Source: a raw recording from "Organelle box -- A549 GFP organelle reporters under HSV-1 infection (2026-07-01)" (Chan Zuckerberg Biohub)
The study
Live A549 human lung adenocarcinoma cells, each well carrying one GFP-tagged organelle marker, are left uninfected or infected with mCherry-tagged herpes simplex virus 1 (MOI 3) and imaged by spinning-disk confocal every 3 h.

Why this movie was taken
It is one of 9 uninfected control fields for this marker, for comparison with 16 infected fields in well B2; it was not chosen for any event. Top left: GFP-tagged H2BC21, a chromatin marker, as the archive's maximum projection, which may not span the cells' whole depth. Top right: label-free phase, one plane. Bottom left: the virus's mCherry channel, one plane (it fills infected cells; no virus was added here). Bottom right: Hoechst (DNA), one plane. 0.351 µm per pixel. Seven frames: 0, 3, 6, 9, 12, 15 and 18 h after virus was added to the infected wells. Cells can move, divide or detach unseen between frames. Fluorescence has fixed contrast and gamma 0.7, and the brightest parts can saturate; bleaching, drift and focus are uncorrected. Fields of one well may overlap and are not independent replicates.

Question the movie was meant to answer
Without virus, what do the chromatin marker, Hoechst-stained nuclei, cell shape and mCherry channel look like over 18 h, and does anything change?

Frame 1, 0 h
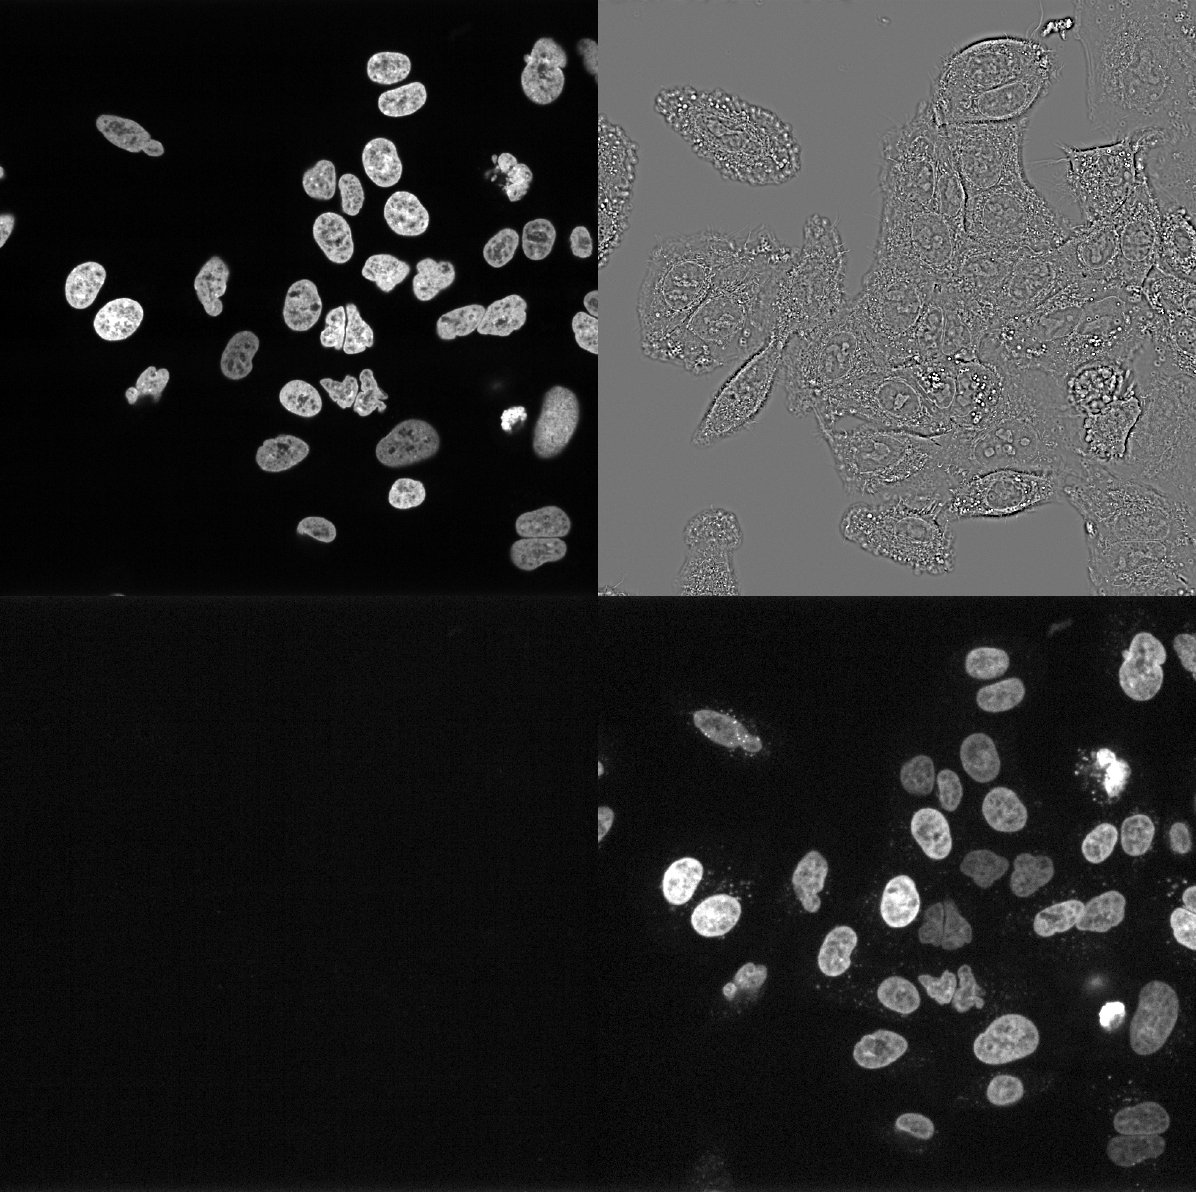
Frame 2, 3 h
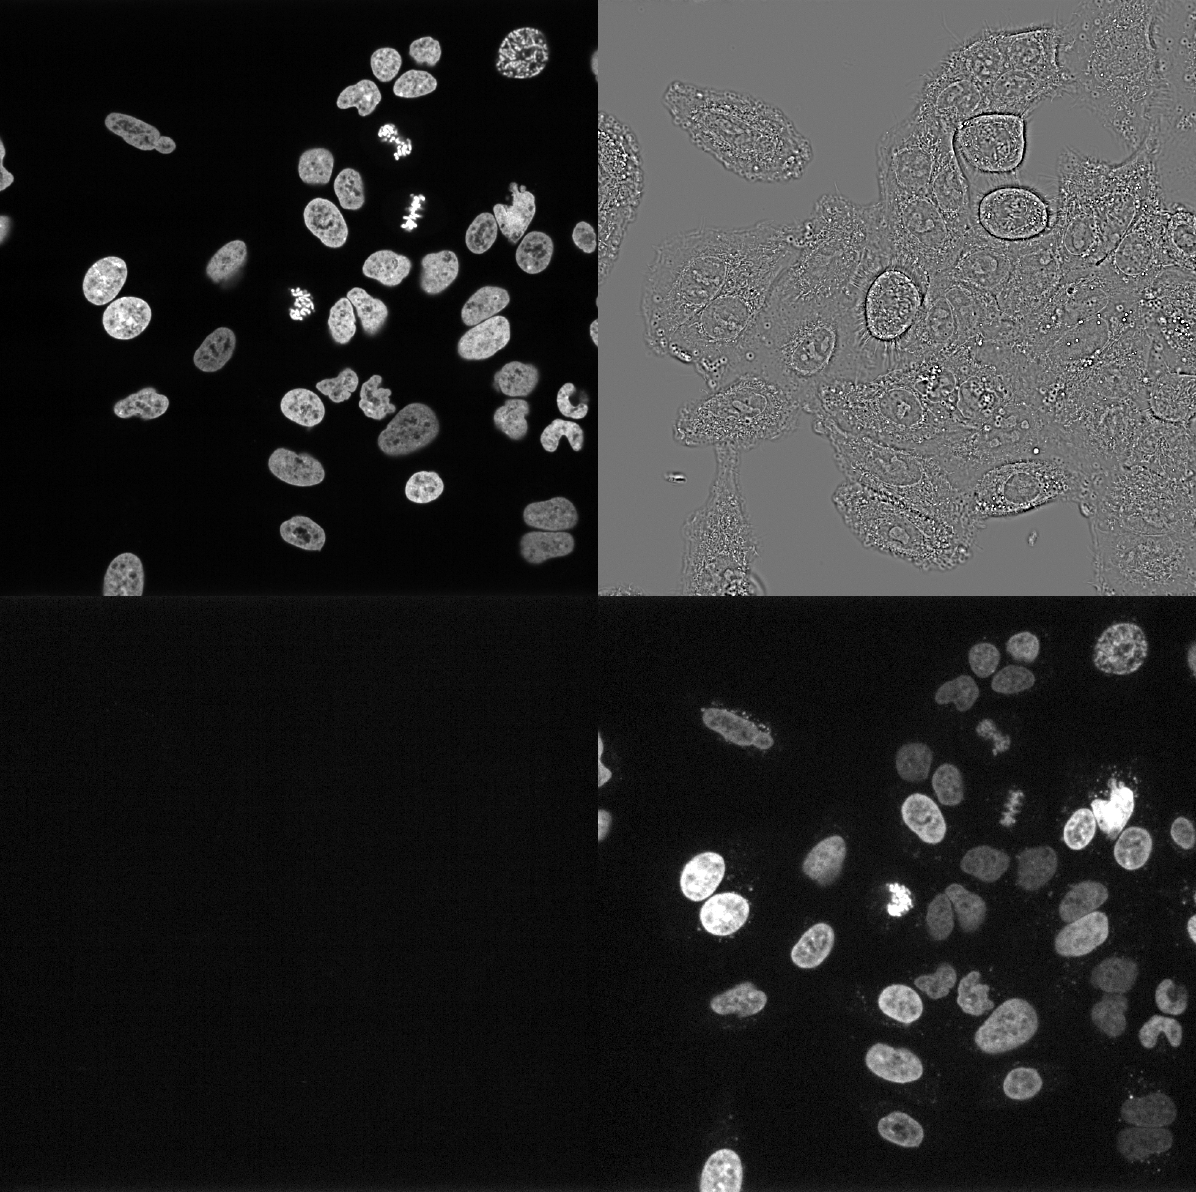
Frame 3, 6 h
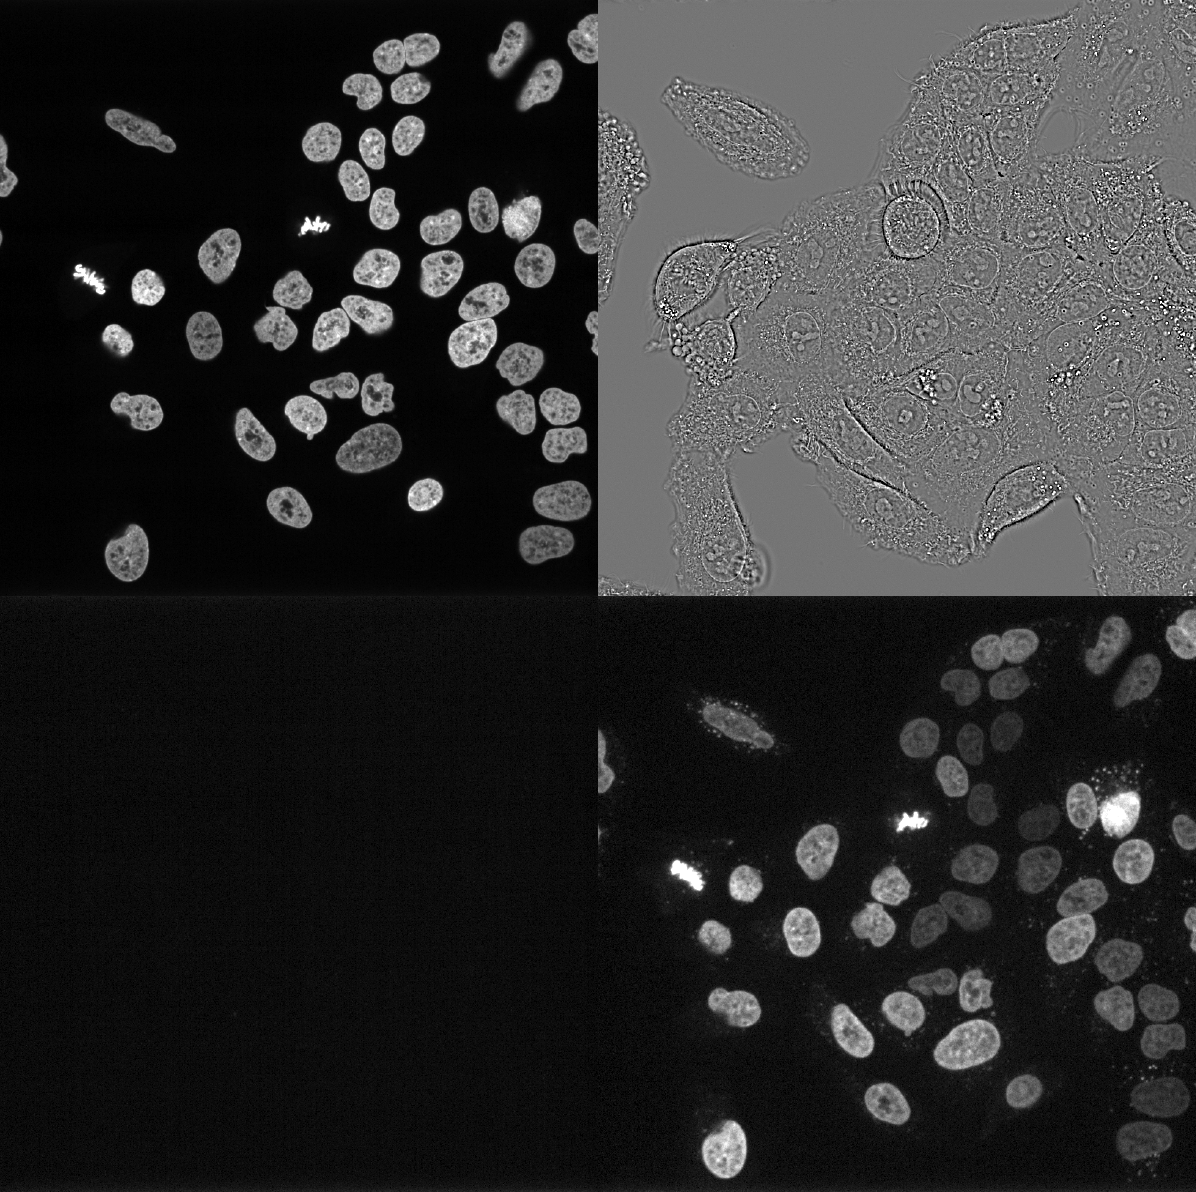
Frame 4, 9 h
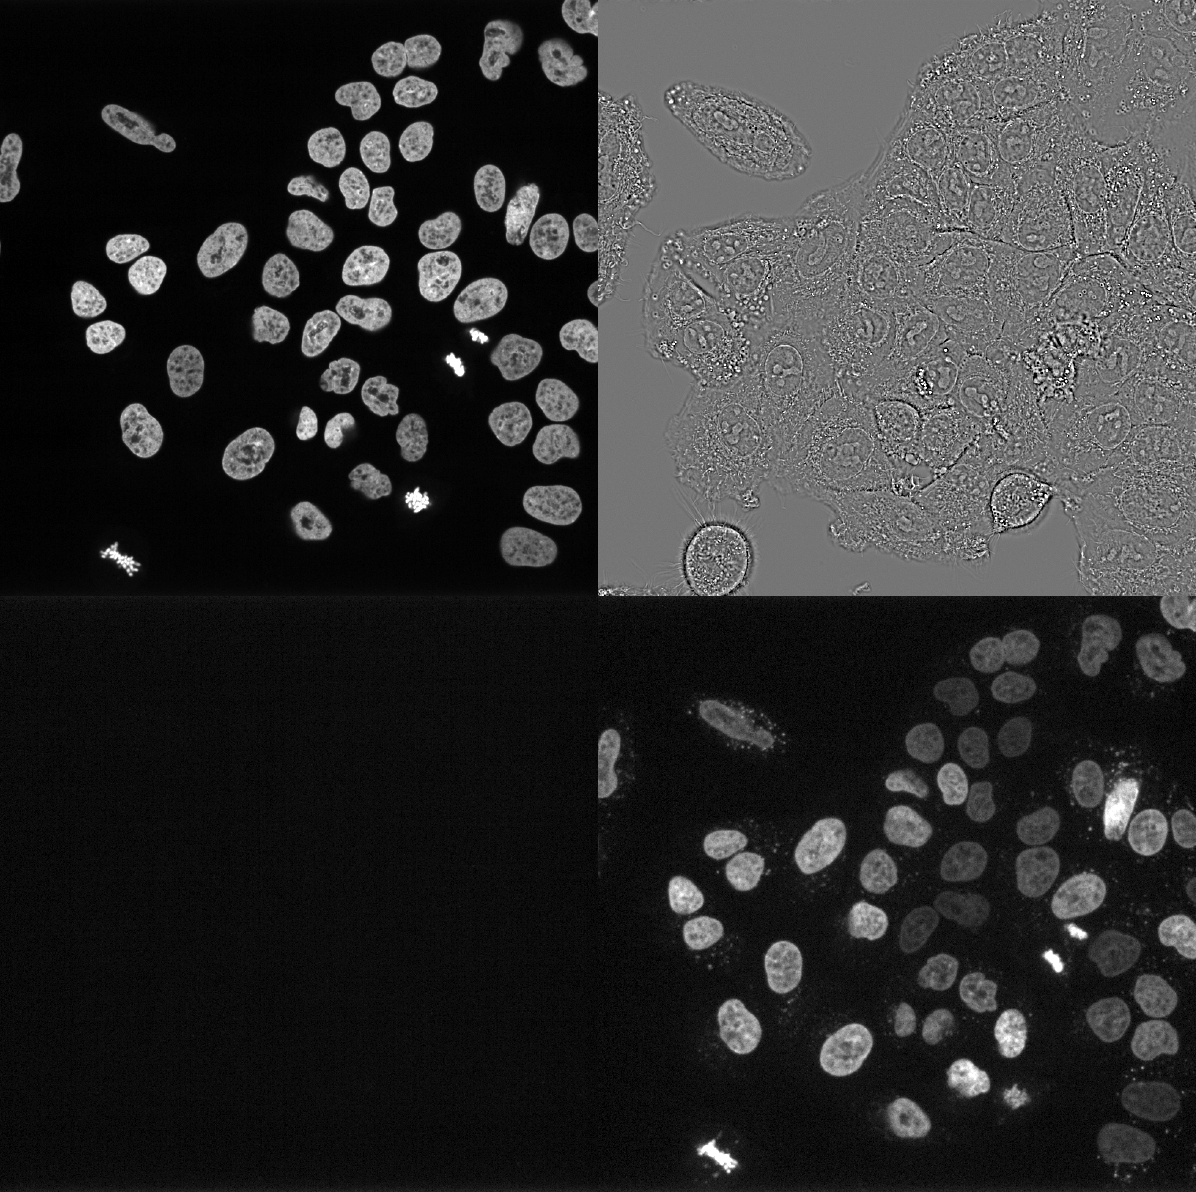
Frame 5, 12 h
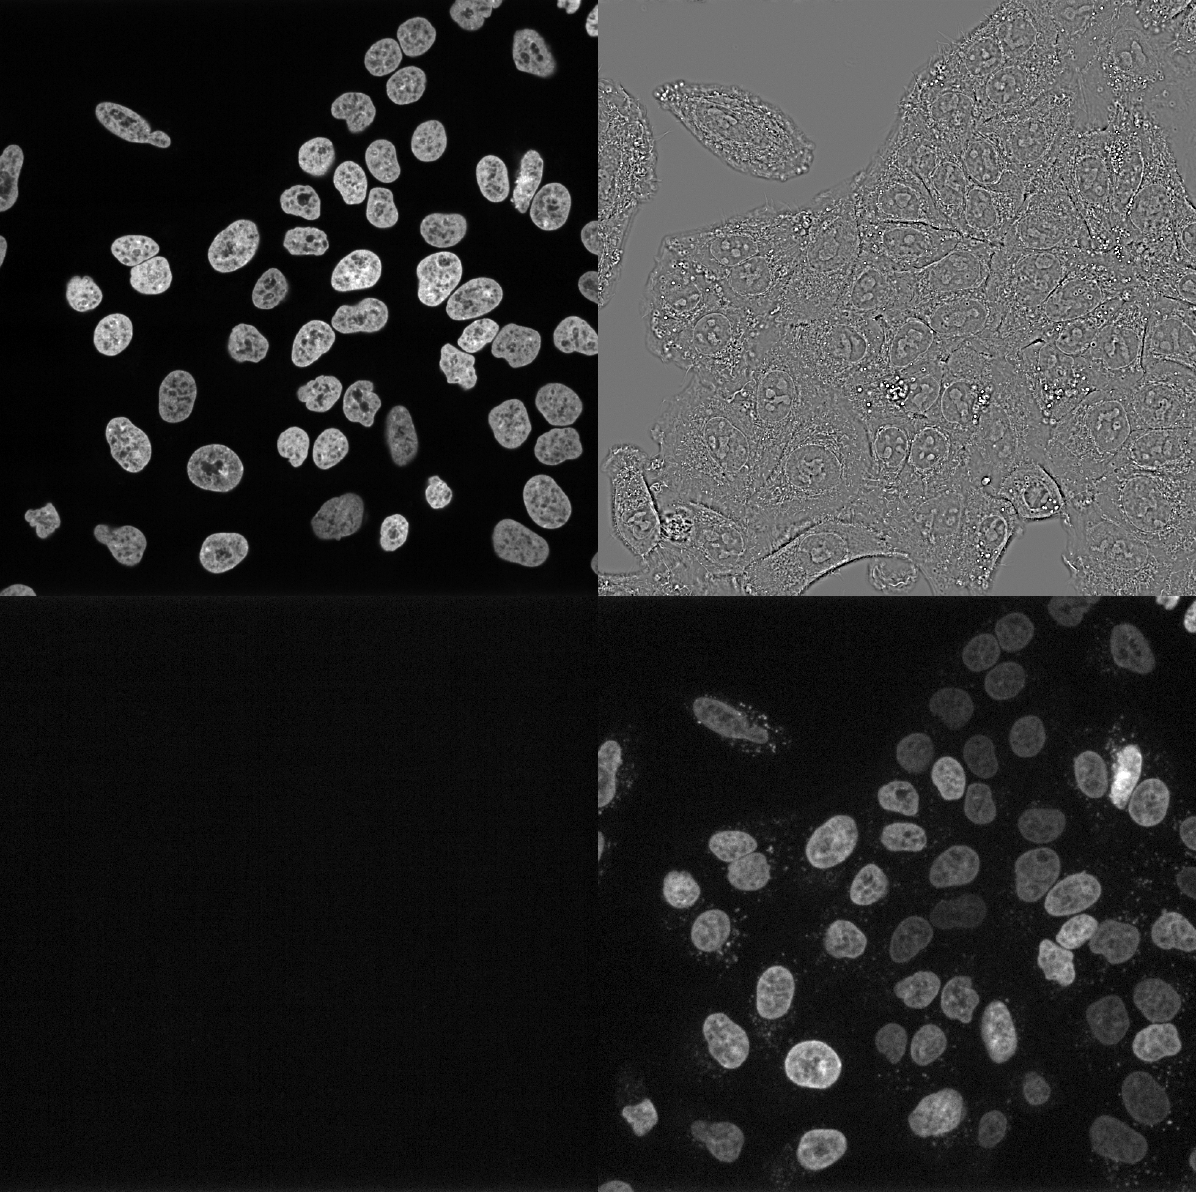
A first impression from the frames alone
A fragmented, Hoechst-bright nucleus apparently recovers and may enter mitosis about 18 h later. Seen: scattered H2B fragments around a lobed mass at 0 h, a budded nucleus at 3 h, a compact one at 6 to 12 h, a broad mottled one at 15 h, and a Hoechst-bright chromosome cluster in a rounded cell at the same place at 18 h. Known: apoptotic fragmentation normally does not reverse to mottled interphase chromatin. Inference: the 0 h picture may be a faulty mitotic exit (missegregation, slippage or failed cytokinesis) rather than death. The cell would then keep unusually high DNA or dye and reach its next mitosis one cycle later. That would be a damaged nucleus re-forming as a single cycling nucleus without obvious arrest. Debris lying over a healthy cell is the main alternative.

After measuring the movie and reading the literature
Misshapen, fragmented nucleus survives and probably enters mitosis
In one cell of an uninfected lung-cancer culture, a lobed, fragmented and dye-bright nucleus became smooth over about 6 hours and was probably in mitosis at 18 hours, which resembles the known survival of cells with misshapen or micronucleated nuclei rather than a reversal of death.

What cannot be tested comes first. There is no frame before 0 h, so a faulty division is not seen. There is no caspase or envelope marker, so neither death nor rupture is tested. The film ends at 18 h, so the outcome is unknown. The whole sequence is one cell, with no second case in four other movies.

That cell, on the edge of an uninfected A549 sheet, begins with two bright lobes and several H2B-positive fragments. In phase it is spread, granular and held by retraction fibres, so it does not look like a corpse. At 3 h the nucleus is one budded mass, by 6 h it is smooth, and at 15 h it is a broad oval with nucleolar holes. Solidity rises from 0.86 to 0.97. The fragments leave the H2B channel; whether they fused, degraded or left the depth is unseen.

At 18 h a small chromosome cluster lies about 10 pixels from the last position. Both flanking nuclei have been replaced by pairs, so by elimination the cluster belongs to the focal cell. It is probably mitotic, but it is the smallest and dimmest of eight figures compared, and its cell is at the small end. Death at mitosis or a partial view is possible.

The first reader's faulty exit is plausible: H2B signal is about twice that of two small neighbours, and A_2_7 has similar frayed nuclei that look smoother later. A complete new cycle is not shown. H2B signal is flat from 3 to 15 h, but so were 8 of 30 automatic tracks, and 4 of 8 that started high, so flatness decides nothing. High Hoechst reflects dye load at least in part, since the dye ratio ran from 0.28 to 1.36 among mitotic figures.

Shape recovery alone is not unique: a second lobed nucleus in the field smoothed from 0.88 to 0.97 by 9 h without dividing by 18 h. Multilobed nuclei in A_2_0 did not divide in the available frames.

The GFP panel is a maximum projection with gamma and saturation. It could place overlying fragments on the nucleus or hide chromosomes outside its depth, and its sum is not DNA content. It is unlikely to create the lobes and buds, which Hoechst shows too in a single plane. Three-hour sampling leaves identity at 18 h inferred.

The nearest paper opened, PMC7502055, already shows micronucleated H2B-GFP cells, including untreated ones, dividing. Bleb reabsorption (PMC13761373) and mitosis of binucleated cells (PMC5355243) are also known. What remains new is one coarse, drug-free A549 example.

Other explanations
Interphase herniation or rupture in an already G2-like cell (about 22%). For: high, flat H2B; buds on one edge; bleb reabsorption is documented (PMC13761373). Against: two lobes and several detached fragments are more than one bleb; flat H2B is common in this movie. Missing test: envelope or NLS reporter.

Debris over a healthy cell (about 12%). For: persistent Hoechst-only dots; the fragments vanish. Against: no separate smooth nucleus under the lobes at 0 h, and buds are continuous with the nucleus at 3 h. In a projection some fragments could still lie above the cell.

Reversal of apoptosis (about 6%). For: a compact, bright, fragmented nucleus recovers; anastasis is published. Against: spread cell in phase, no death stimulus, no caspase marker.

18 h cluster from a neighbour (about 8%, a tracking issue). Against: each neighbour has a daughter pair. The focal and right-hand dye ratios are alike (1.00 and 1.01), so this rests on position and Hoechst sums.

Cluster is dying chromatin, not mitosis (about 25%, separate question). For: lowest signal, small granular rounded cell. Against: chromosome-like rods.

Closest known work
Nearest: PMC7502055 (opened by passages): HeLa H2B-GFP imaged to 96 h. Micronucleated cells, including untreated controls, divide repeatedly, with delay and more mitotic errors; micronuclei mostly persist and a minority are reincorporated at mitosis; two nuclei can fuse before mitosis. Same: abnormal H2B nuclei go on to mitosis. Left as new: one A549 cell, no drug, a grossly lobed nucleus that smooths within one interphase.

PMC13761373 (opened by passages): nuclear blebs in MEF and HT1080 last until mitosis or are reabsorbed in interphase. Differs: single blebs, NLS-GFP.

PMC5355243 (opened by passages): binucleated cells from failed cytokinesis enter bipolar or multipolar mitosis. Same: the inferred route. Differs: asbestos, HBEC and MeT5A cells, failed division filmed.

PMC6170572 (review, opened by passages): anastasis, with recovery from nuclear condensation and more micronuclei. Differs: a death inducer is given and washed out; caspase activity documented.

PMC9520339, PMC5717346 (listed in a check, not opened): survival after slippage and post-mitotic micronucleation with drugs.

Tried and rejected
- Loose apoptotic body: rejected for the main mass by phase and by buds continuous with the nucleus.
- Hoechst as a DNA measure: rejected for saturation (27% of focal pixels at 0 h), single plane, field-wide decline and large ratio differences.
- Flat H2B as proof of no S phase: weakened by calibration (8 of 30 tracks flat or falling). Tracks there are automatic, some links cross mitoses, and candidate divisions were not checked by eye.
- Automatic watershed split or merged the focal nucleus; re-done with hand-placed seeds.
- Automatic fragment search returned mostly nucleoplasm around nucleoli and anaphases; it recovered the known 0 h case and the multilobed A_2_0 nuclei but no second full sequence.
- Infected movie as a death comparison: not usable, virus remodels chromatin.

